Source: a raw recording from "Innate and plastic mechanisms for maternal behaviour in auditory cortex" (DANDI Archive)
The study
The authors ask how much of the auditory cortex's sensitivity to pup distress calls is innate, and how experience with pups and oxytocin shape it. They imaged calcium in excitatory or inhibitory neurons of female mice during pure tones, recorded pup calls, or calls morphed to be faster or slower. 'Prototypical' calls have the most common interval between syllables.

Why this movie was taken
It is one of many recordings collected to compare responses across sounds and stages of co-housing. This C57BL/6 virgin female was co-housed with a mother and litter while slowed pup calls were played, and imaged after she had begun to retrieve pups. Two-photon imaging in vivo shows a calcium indicator (type not recorded) in excitatory neurons; a cell brightens as calcium rises with firing. One grey panel, with no correction for motion or bleaching. Prototypical and non-prototypical calls were played, but sound times are not stored, so no brightening can be tied to a particular call. The clip is raw frames 60-293 of 1220, 0 to 59.14 s, about 0.26 s per frame. A 3-frame running mean (0.8 s) and slight smoothing blur fast events. Contrast is fixed, gamma 0.7. Scale is not recorded; the picture may be rotated or mirrored.

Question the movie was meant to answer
Which excitatory neurons, if any, change in calcium during a session of prototypical and non-prototypical calls, when, and how strongly?

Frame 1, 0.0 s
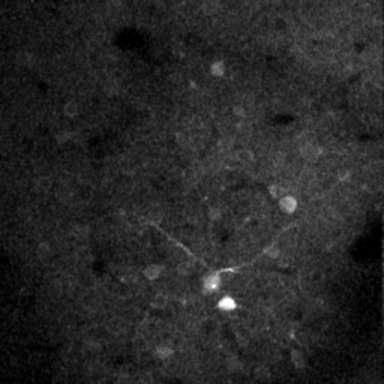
We are looking into the auditory cortex of a living mouse, where excitatory neurons sit among unlabelled cells, a haze of fine labelled processes, and dark gaps that are probably blood vessels blocking or lacking signal. Sound reaches these neurons mainly through thalamic and local cortical synapses. When a neuron spikes, voltage-gated channels admit calcium, the indicator binds it and the cell brightens; pumps and buffers then clear the calcium, usually over a second or so. Excitatory cortical cells often fire sparsely, so each call should recruit only a few. The session probes which of them respond to typical and atypical pup-call timing in a virgin that heard slowed calls and now retrieves pups.

At this moment most neurons are probably near rest: many are faint discs or rings, the rings suggesting indicator kept out of the nucleus. A few stand out: one neuron with a lit process leaving its soma and a second process nearby that may also be its own, a very bright compact cell beside it, and a round, evenly filled cell farther off. One frame cannot say whether these are firing or simply hold more indicator; filled nuclei can also mark overexpressing or unhealthy cells. Only change over time will tell.

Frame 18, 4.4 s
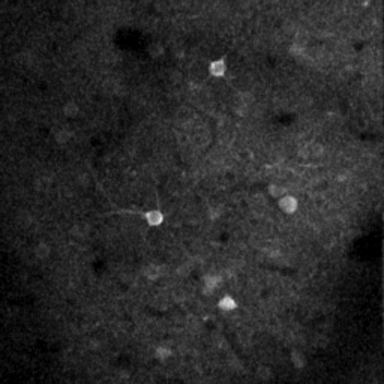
Activity passes from one small set of excitatory neurons to another, as expected of a sparse cortical code. The neuron with lit processes was ending a calcium transient. Both processes fade together, mostly within 0.8 s, supporting a shared owner, while its soma dims over about 2 s. Thin dendrites probably clear calcium faster because they have more membrane per volume. The compact bright neighbour declines more slowly, from a higher level. Between 1.8 and 2.6 s a faint neuron far off brightens modestly with a short process, then dims.

From 3.8 s one widely separated neuron, and within about 0.3 s another, brighten sharply from faint or modest levels. The first lights fine dendrites, probably because back-propagating spikes open calcium channels there. Their bright rims and dimmer centres fit indicator kept out of the nucleus. Shared input, possibly a call, could recruit both, but so could spontaneous activity. Some faint cells blur at 4.4 s, so slight focus drift may contribute, though it would hardly produce such large rises. The evenly filled round cell stays constant, making high resting indicator more likely than firing.

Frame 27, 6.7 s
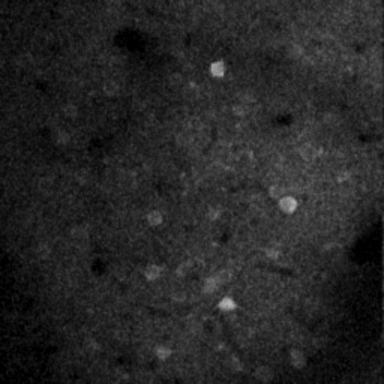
The two neurons that fired together now recover at different rates, with no clear new recruitment. The one with lit dendrites is already past its peak at 4.6 s; it loses nearly half of its somatic calcium signal by 5.1 s and fades to a faint disc by 6.7 s. Its partner keeps brightening until 4.9 s, then dims to somewhat over half its peak and stays well above its earlier level. The first probably stopped firing after a brief burst, while the second may have fired longer, carried more calcium, or buffered it differently.

The partner also shows a thin process until 4.9 s that is gone soon after, so both neurons, not just one, lit their dendrites; these fade before the somata, again fitting faster clearance in thin branches. As the rims dim, the centres look relatively filled, so some indicator may reach the nucleus, where calcium lags, though a small focus shift could mimic this.

The compact bright neuron falls by about a quarter, with a slight rebound near 5.4 s that may be a few spikes. The evenly filled round cell stays bright, arguing against general signal loss.

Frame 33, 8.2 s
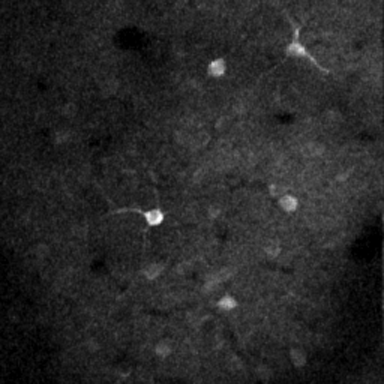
A second paired calcium event begins here: two widely separated excitatory neurons, faint or barely detectable until 7.4 s, start to brighten by 7.7 s and are still climbing at 8.2 s. One is the neuron that lit its dendrites near 4 s, firing again after only a few seconds; the other is the far-off cell that brightened modestly near 2.3 s. The first neuron's earlier partner creeps up only slightly, so the pairing has changed. Both probably fire several spikes, because each soma brightens strongly and several dendrites light with it. The dendrites appear as early as the soma, fitting back-propagating spikes that open calcium channels along the branches, though the 0.8 s averaging hides which comes first. The bright rim around a dim centre again suggests indicator largely kept out of the nucleus.

The shared onset suggests common input, perhaps a call or a spontaneous network event. Some faint cells blur again, so brain movement may accompany the event, and a focus shift could help reveal the branches. It would hardly explain both large somatic rises while the evenly filled round cell stays nearly steady. Most other neurons show no clear rise, so recruitment remains sparse.

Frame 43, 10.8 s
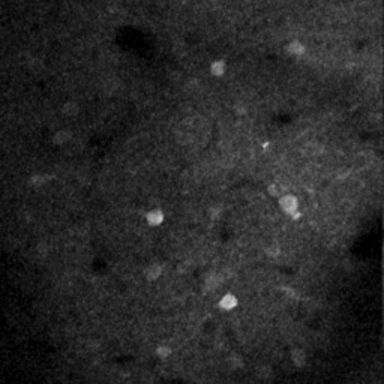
The paired event ends, and activity moves to other cells and to isolated processes. Both neurons lose their dendritic signal before their somatic signal, as in the first pair: one shows almost no branches by 9.5 s, the other keeps them until 9.0 s and loses them by 10.0 s. The second soma stays bright longer, so it probably fired longer or took in more calcium. Its dim centre has filled in while the rim fades, supporting slow calcium exchange with a partly labelled nucleus.

Meanwhile a short process far from both lights up by 9.5 s and fades by 10.8 s. Two compact spots also appear, one beside the evenly filled round cell by about 10.0 s and one in the neuropil from 10.2 s. They are probably bits of dendrite, spine or axon from neurons outside the plane, or local calcium events, though a small focus shift could contribute. The round cell hardly changes, so its neighbouring spot probably belongs to another neuron. One already bright soma rises further between 10.2 and 10.8 s, probably renewed firing.

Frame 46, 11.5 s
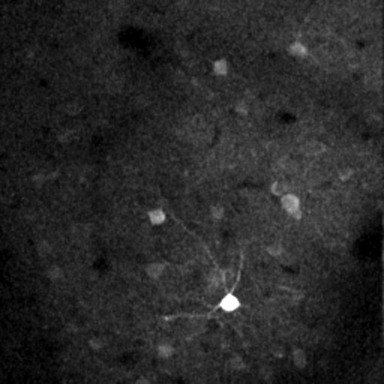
One excitatory neuron now fires strongly on its own, probably in a burst of spikes, unlike the earlier paired events. Already bright at 10.8 s, probably the soma then rising, it shows an intense rim around a dimmer centre at 11.0 s and is evenly white by 11.3 s. Calcium may have reached indicator in the nucleus, but the display is saturated, so its peak and final rise are hidden.

Two dendrites light by 11.0 s and a longer third by 11.3 s, still strengthening at 11.5 s. Back-propagating spikes cross dendrites in milliseconds, so this staggered appearance probably reflects calcium building over repeated spikes, not a travelling wave. The third branch passes near another bright soma that does not brighten, giving no sign of joint recruitment.

The neuropil spot fades by 11.5 s, fitting a brief local event. The tissue also shifts slightly and faint cells change outline, so movement may contribute there, but hardly to the burst.

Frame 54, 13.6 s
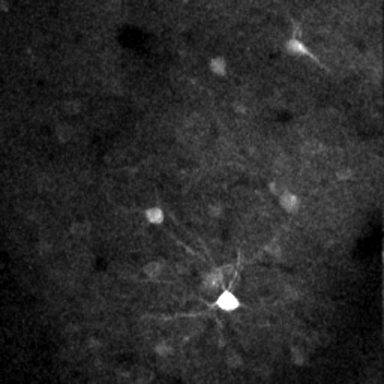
The burst neuron pauses, then fires again, this time together with its hazy neighbour and a distant neuron. Its dendrites dim by 11.8 s and are almost gone by 12.3 s, while its soma stays saturated. That again fits faster calcium clearance in thin branches, so the dendrites track its firing better here than the clipped soma.

Between 12.8 and 13.3 s its own branches relight, and the distant neuron, one of the pair near 8 s, brightens with its processes, still strengthening at 13.6 s. The hazy soma beside the burst neuron more than doubles its calcium signal. Extra branches on either side of it follow the same tracks that were lit at 0 s and stayed dark during the burst neuron's first volley, so they probably belong to the hazy cell, not to the burst neuron. Back-propagating spikes in all three cells are the likely cause. Shared input, sound-driven or spontaneous, could link them.

The tissue shifts and several cells blur at this onset, and the round cell dims by about 15%. Movement or arousal might accompany the firing, and a focus change could expose extra branches, but would hardly explain these strong rises.

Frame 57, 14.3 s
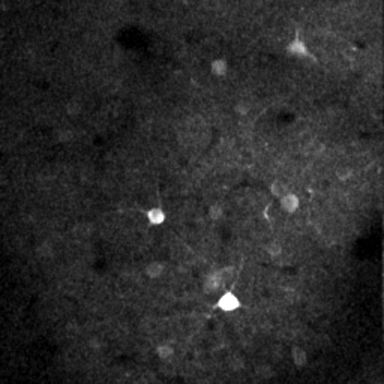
Activity is handed on again: the burst neuron, its hazy neighbour and the distant neuron stop firing or slow down while another excitatory neuron becomes more active. The long branches of the burst and hazy cells fade steadily from 13.8 s and are mostly faint traces by 14.3 s, though the burst neuron's soma remains saturated. The distant neuron dims too, and its main process appears shorter as the calcium signal drops along it.

Meanwhile, the already bright soma lying toward those long branches, the repeatedly active cell of the pairs near 4 and 8 s, climbs steadily from about 13.6 s, and two thin processes of its own become clearer by 14.1-14.3 s. A new burst of spikes probably drives this, loading soma and dendrites together. The lag of roughly half a second or more could reflect later input or local excitation, but timing alone cannot show a connection.

A short curved process beside the evenly filled round cell lights from 14.1 s, probably belonging to a neuron outside the plane. Faint somata sharpen as the tissue shifts, so refocusing may help reveal it. The hazy soma outlasts its fading branches, as expected of slower somatic clearance.

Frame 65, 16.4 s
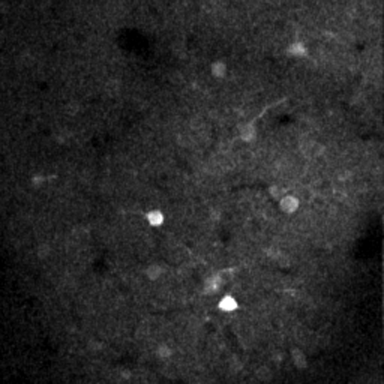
Several excitatory neurons take turns over these two seconds, so the activity looks like overlapping small events, not one shared burst. The bright soma that began climbing near 13.6 s keeps its dendrites lit and strengthening to 15.4-15.6 s. They then fade quickly, with mostly one faint branch left at 16.4 s, so its spiking probably stopped near 15.6 s. Meanwhile the burst neuron's branches vanish by about 15.1 s and its soma stays clipped. The distant neuron that fired with it shows clearer processes at 15.1-15.4 s before dimming, perhaps after a few more spikes.

Branches beyond the evenly filled round cell, and a small cell or dendrite fragment far across the field, light by 15.1-15.4 s and weaken by 16.4 s. Then, by 16.1 s, a previously undetected soma appears with one long process, while the hazy soma brightens along a process that seems to be its own. This further supports real activity in the hazy cell, although slight refocusing may help reveal both.

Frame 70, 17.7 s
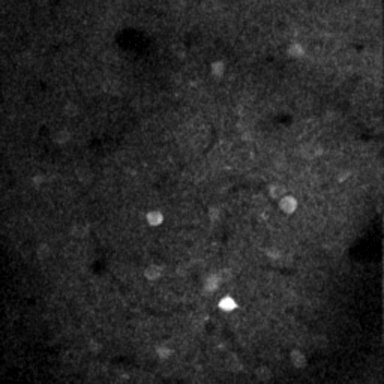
The network enters a quieter spell: calcium is being cleared from the recently active neurons, and no soma shows a clear new burst. The soma that appeared by 16.1 s with one long process holds that process until 16.6 s, then loses nearly all of it by 17.2 s and becomes barely detectable itself. This fits a brief burst over a low baseline. The hazy soma's process also fades by about 17.2 s while its body dims more slowly, again as expected if thin branches clear calcium faster.

The soma that was active until about 15.6 s loses its last branch by 16.9-17.2 s and falls steadily from near white to about the level of the evenly filled round cell, suggesting little further spiking. The burst neuron stays clipped without visible branches, so its decline, if any, is hidden.

Faint specks near the round cell by 17.4 s are too weak to call firing. Dark vessel outlines shift slightly, so focus drift may hasten some fading, but the round cell holds steady.

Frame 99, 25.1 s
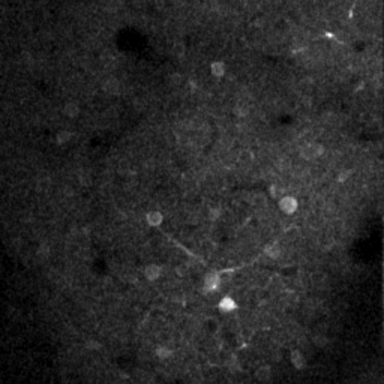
A mostly quiet spell, broken by three brief events, gives way to a new burst of dendritic calcium. By 18.9 s two small structures far from the burst neuron brighten, fading by 20.2-21.5 s. The soma last active at 15.6 s joins them, doubling between 18.7 and 19.5 s with a short process, probably a brief burst, before dimming to a faint disc by about 22.5 s. The burst neuron's soma leaves saturation and falls to 22.0 s, then rises by about 70% to clip again at 22.8 s; its corners brighten but no long branch lights, suggesting a smaller volley than before.

Between 24.3 and 25.1 s two long branches light and converge near the hazy soma, which triples in brightness with an intense spot at its edge. They follow the tracks lit at 0 s. The burst neuron, already declining, changes by a tenth at most, so the hazy cell is the likelier owner. One branch reaches the dimmed soma, now a crisp ring about twice as bright, perhaps fresh cytoplasmic calcium in that cell too. Far-off dendritic segments light as well, probably from neurons outside the plane. Sharper outlines suggest refocusing contributes, but the round cell stays steady.

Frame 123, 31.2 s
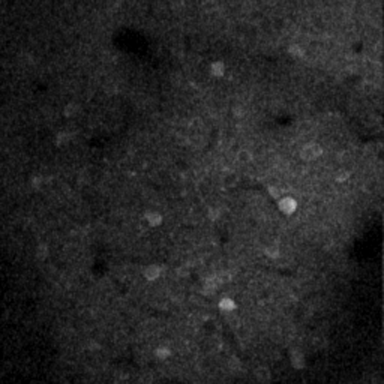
The hazy cell's burst ends as two widely separated neurons fire together. The long branches lose nearly all their calcium signal by 26.1 s, leaving a short stub beside the hazy soma, whose bright spot also goes. The hazy soma fades slowly to a diffuse patch by 31.2 s, as expected if a large cell body clears calcium more slowly.

From about 26 s the ring-shaped soma brightens again, and within about 0.3 s a distant compact soma rises with it, both peaking near 26.9 s. They are the same two neurons that fired together near 4 s. The ring's centre fills by 27.1 s, with calcium probably reaching some nuclear indicator. The branch passing it was lit at 0 s while this soma was faint, so it more likely crosses the cell than belongs to it.

About a second later, by 27.4-27.7 s, the distant neuron with short branches that fired near 8 and 13 s brightens modestly. The first two show a weaker joint rise at 29.4-30.2 s. Repeated shared input is possible but unproven. The burst neuron keeps dimming apart from small rebounds while the round cell holds steady, so it probably fires little.

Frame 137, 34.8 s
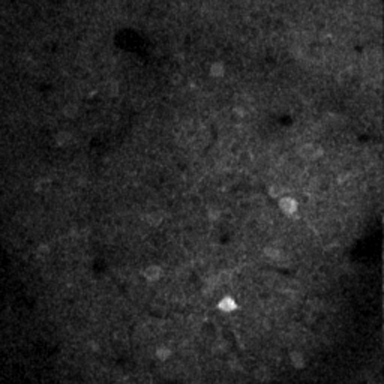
The burst neuron ends its decline and starts firing again, after another single cell gives a brief response. A modestly bright soma far below the burst neuron's level rises by about half at 32.0-32.5 s and is back near its resting level by 33.3 s, probably a few spikes. The burst neuron's soma keeps dimming to about 34.3 s, as calcium is pumped out with little new entry, then brightens sharply by 34.8 s. A new volley of spikes opening voltage-gated channels best explains such a fast reversal. The corners of the soma brighten too, probably the bases of its dendrites, but no long branch clearly lights yet, so the volley may have only just begun or be smaller than the earlier bursts.

The hazy neighbour stays faint, showing that these adjacent cells can fire separately. A compact soma across the field fades almost to background by about 33.5 s, finishing its recovery. By 34.8 s a short process far off and a faint one beyond the round cell appear, possibly recruited together with the burst neuron, though slight refocusing could reveal them. The round cell shows no matching rise, so focus alone hardly explains the burst neuron's jump.

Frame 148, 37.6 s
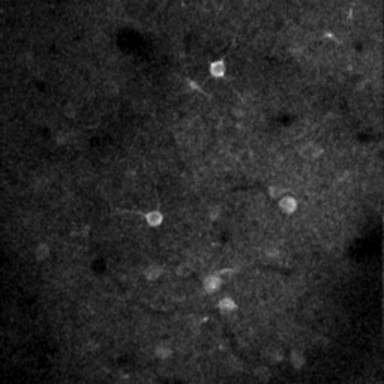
Activity passes through three groups in under three seconds. The burst neuron's volley is brief: its soma peaks at 35.1 s and dims by 35.3-35.8 s. Its hazy neighbour then fires, its rise about 0.7 s behind, with long branches faint on both sides at 35.1 s and clear by 35.3 s, and a bright spot in its soma. The branches stay lit as the burst neuron dims, and one passes a soma that is still faint. That makes the hazy cell their likeliest owner, with back-propagating spikes the probable calcium source.

A forked process far away lights by 35.8 s and peaks around 36.4 s. Its thin arms then fade before its stem and swollen end, probably part of a dendrite or small soma from a cell mostly outside the plane.

Between 37.1 and 37.6 s two distant neurons brighten together with crisp rims, including the faint soma beside the branch, which now lights its own process. This is the third joint event of the same pair, after those near 4 and 26 s, and its members again start within about 0.3 s of each other. Shared input, sound-driven or spontaneous, could recruit both. Slight refocusing may sharpen them, but the round cell stays steady.

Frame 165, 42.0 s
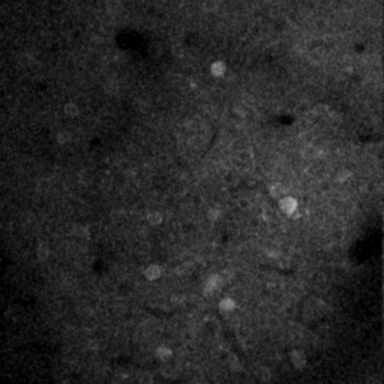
The paired event ends and the two neurons recover at different rates, as near 4 s, while the network becomes quiet. One neuron peaks by 37.9 s, loses its processes and most of its somatic calcium signal by 39.2 s, then fades to a faint ring, so its burst was probably brief. The other peaks later, at 38.2-38.7 s, when its rim becomes intensely bright, and then declines slowly; at 42.0 s it remains well above its surroundings. Longer firing or a larger calcium load would explain this. Its dim centre evens out with the rim by 39.9 s, again suggesting slow calcium exchange with some nuclear indicator.

The forked process shrinks to a small spot, and the hazy neuron's branch disappears by 38.4 s while its soma lingers. The burst neuron dims steadily by about a third, with no sign of firing.

A short process with a nearby spot lights at 41.2 s and is almost gone by 42.0 s, probably a brief dendritic event from an out-of-plane neuron. Specks beside the steady round cell at 42.0 s could be new dendritic activity, but faint rings sharpen too, so refocusing is possible.

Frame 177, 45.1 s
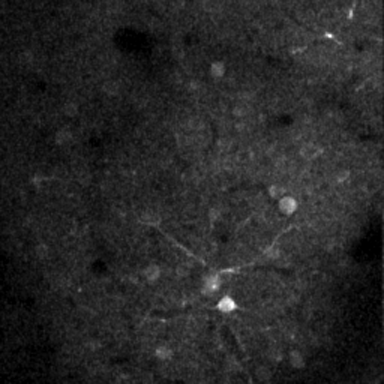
After about two quiet seconds, the burst neuron and then its hazy neighbour fire again, in the same order as near 35 s. The burst neuron dims slightly until 44.0 s, then rises fourfold by 44.8 s. Its corners brighten and fine processes light to its sides, probably dendrites loaded by back-propagating spikes. The hazy cell begins to rise at 44.6-44.8 s, and by 45.1 s two long branches and a bright spot in its soma are clearly lit; its half-rise trails by about 0.5 s. The branches' convergence on the hazy soma strengthens the case that they are its own. The repeated order could reflect shared input with different latencies or a connection. Near 25 s, however, the burst neuron had fired two seconds earlier and hardly changed as the hazy branches lit, so a fresh volley there seems not to be required.

Far across the field, several process segments light by 44.5 s and strengthen, probably dendrites of out-of-plane neurons. The specks beside the round cell become a brief short process at 43.0-43.5 s, favouring a local dendritic event, while the round cell itself stays nearly steady.

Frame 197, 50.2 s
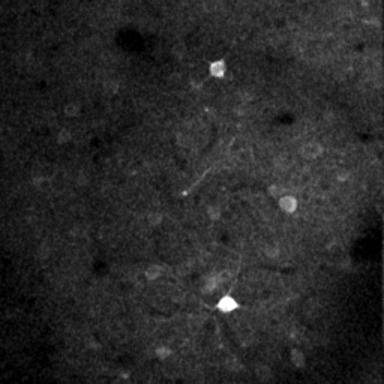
The burst neuron and a distant excitatory neuron fire together after several seconds of recovery. First, the hazy cell clears its dendritic calcium: its branches shorten by 45.8 s and are gone by 46.9 s, while its soma fades slowly. Near 47 s the cell that lit one long process at 16 s faintly relights it. The burst neuron dims to 48.1 s.

The distant soma, a member of the pair near 4, 26 and 37 s, brightens modestly from 48.1 to 48.6 s, showing a rim and corners, as a small structure at the field's edge flashes and then fades. The burst neuron rebounds slightly at 48.6-48.9 s. The distant soma dims, then rises strongly by 50.2 s, just as the burst neuron's soma clips. The burst neuron lights one thin process curving past the hazy cell and others sideways and away from it, probably dendrites loaded by back-propagating spikes. The hazy cell's long branches stay dark, strengthening their assignment to that cell.

A beaded process between the two active neurons also lights, probably a dendrite from an out-of-plane cell. Shared input could explain the timing. Faint outlines sharpen slightly, but the round cell's steadiness argues against focus alone.

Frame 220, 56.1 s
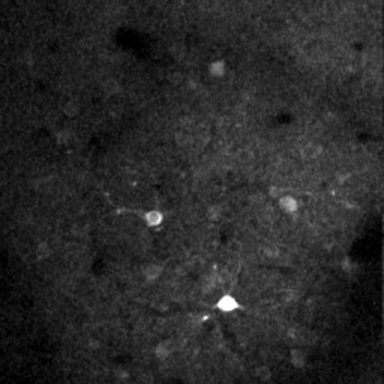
The network goes from recovery through small handovers to a new, wider recruitment. The burst neuron keeps its dendrites lit to 51.2 s and loses most of their signal by 52.2 s; its soma leaves saturation by about 55.0 s, so it probably stopped firing soon after 51 s. Its distant partner dims sooner, fitting a briefer burst. A spot with fine branches then flashes at 52.2 s and fades, probably dendrite from an out-of-plane neuron. From 53.3 s a small soma beside the large dark vessel-like gap lights one long process, strongest at 54.0-55.0 s and nearly gone by 56.1 s.

From 55.6 s the burst neuron fires again, its thin curved dendrite relit by 56.1 s, as a faint neuron brightens about 14-fold into a crisp ring with a beaded branch. This is the cell that paired with the distant soma near 4, 26 and 37 s; that soma hardly changes now. An intense spot near the burst neuron and segments beyond the round cell light too, probably dendrites crossing the plane. Shared input could explain this, with slight refocusing contributing, but the round cell does not brighten. The hazy cell's long branches stay dark, so it again need not join.

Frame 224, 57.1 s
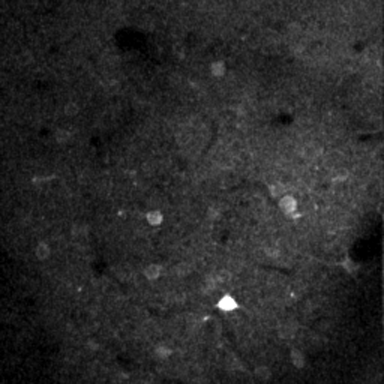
The wide recruitment is brief: its neurons are already clearing calcium as smaller structures elsewhere begin to signal. The burst neuron's curved dendrite fades by 56.6-56.8 s and the intense spot near it weakens, so spiking has probably slowed or stopped, although the clipped soma hides its own decline. The ringed neuron loses most of its beaded branch, leaving an isolated bead by 57.1 s, while its rim dims and its centre evens out by 56.6 s. That is faster than in some earlier cells and fits a short burst, with some calcium probably reaching nuclear indicator.

From 56.8 s the small soma beside the large vessel-like gap brightens again and relights a thin process, suggesting renewed firing. A short distant process, a fragment at the round cell's edge and two small spots also appear, probably dendrites of out-of-plane neurons. Faint rings and dark vessel outlines sharpen as well, so refocusing may reveal some of these; the round cell itself shows no matching rise.

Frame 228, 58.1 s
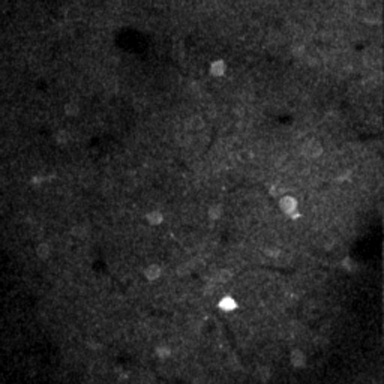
The network is mostly clearing calcium, with one possible new recruitment just starting. The small soma beside the large vessel-like gap keeps its process lit to about 57.9 s, then loses most of it by 58.1 s while its body dims too. Its second transient is therefore brief, probably only a few spikes. The ringed neuron fades to a modest, even patch and its isolated bead is gone by about 57.6 s, completing its recovery. The burst neuron stays clipped, but its corners draw in, suggesting calcium is falling in the dendrite bases, and the spot near it nearly vanishes.

The fragment at the round cell's edge outlasts the other small structures, probably because its parent dendrite holds more calcium or is still active. A fine process near the ringed neuron becomes visible from 57.6 s. By 58.1 s a distant soma brightens with sharper corners, perhaps the start of firing, although the round cell's rim also looks crisper, so slight refocusing may contribute.

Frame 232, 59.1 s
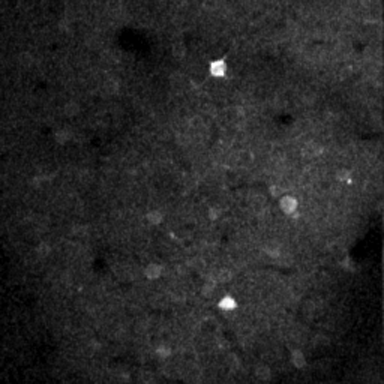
A distant excitatory neuron now fires a strong burst, confirming that its slight brightening at 58.1 s was the start of real activity. Its soma gains an intense rim and corners by 58.4 s, and at least three thin dendrites light by 58.6 s, probably as back-propagating spikes let calcium in. The dendrites weaken by 59.1 s while the soma stays near its peak, so spiking has probably slowed. The dimmer centre again fits partial exclusion of indicator from the nucleus. The burst neuron shows no branches and begins to dim at its edges, so the two cells need not fire together.

A compact spot far from both, beside a faint cell body, appears at 58.4 s and persists, perhaps a dendrite crossing the plane. The fragment at the round cell's edge fades. Faint rings lose definition, suggesting slight focus drift, but the steady round cell argues against this explaining the burst. The clip ends with recruitment still sparse and shifting; without sound times, its link to calls remains open.

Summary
Excitatory neurons in this auditory cortex fire sparsely. Spikes probably open calcium channels in soma and dendrites, the indicator brightens, and clearance dims it, with branches fading before cell bodies. A few neurons recur. The ringed soma near the hazy cell's branch fires near 4, 8, 14-15.6, 19, 26, 37.5 and 56 s. A distant compact soma joins it near 4, 26 and 37.5 s, but fires without it at 48-50 and 58.4 s. Another distant neuron joins the ringed soma near 8 s and fires near 13 s.

The burst neuron fires at 11, 13, 22.4, 34.6, 44.4, 50 and 55.6 s. Its hazy neighbour, the cell with lit processes at 0 s, lights its branches near 13.5, 16, 25, 35 and 45 s. Slight tissue shifts accompany several events, but the round cell stays within about 10%, apart from a 15% dip with blur at 13.6 s, so focus change alone does not explain the large rises.

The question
The movie answers this partly. It shows which neurons change and when: chiefly the burst, hazy and ringed neurons and two distant ones, with several brief responders between. Most visible somata show no clear rise. Undoing the display gamma and subtracting local background gives approximate strengths: up to about 14-fold for the ringed soma, 8-fold for the compact soma, 5-fold for the hazy cell, and at least 4-fold for the often clipped burst neuron. Rings and haze limit these values, and smoothing blurs onsets. Without sound times, it cannot show whether any event was evoked by a prototypical call, a non-prototypical call or neither. In other work, about 5% of superficial auditory cortex neurons burst to a trained sound, and such bursts were largely absent in untrained mice (PMC7459331); whether these bursts are alike is unknown.

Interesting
1. The ringed and compact somata rise together three times, within about 0.2-0.4 s. I am sure of the repeats, less that they exceed chance: each also fires alone, and two other recordings of this field show no tight pairing. A loose, shared input is likelier than a fixed ensemble. Far-off segments that light with the hazy cell at 25 and 45 s also light near 37.6 s with the pair, and stay dark at 35 s. Sound times and silent trials would test this.

2. The burst neuron rises about 0.5-0.7 s before the hazy neuron near 35 and 45 s, and their branches light together near 13 s. But burst-neuron volleys at 11, 22.4, 50 and 55.6 s do not promptly recruit it, and it lights near 16 and 25 s without a clear new volley. The order does not hold reliably in the two other recordings either. Chance or shared input is likelier than coupling; the lag is too long for one synapse. Photostimulating the burst neuron would test it.

3. The round cell stays evenly filled and never clearly responds, here or in those two recordings. Nucleus-filled neurons can respond less (PMC9699699), so it may be overexpressing indicator or unhealthy, or simply silent. I am confident of the steadiness, not the cause. Targeted recording and a nuclear stain would help.

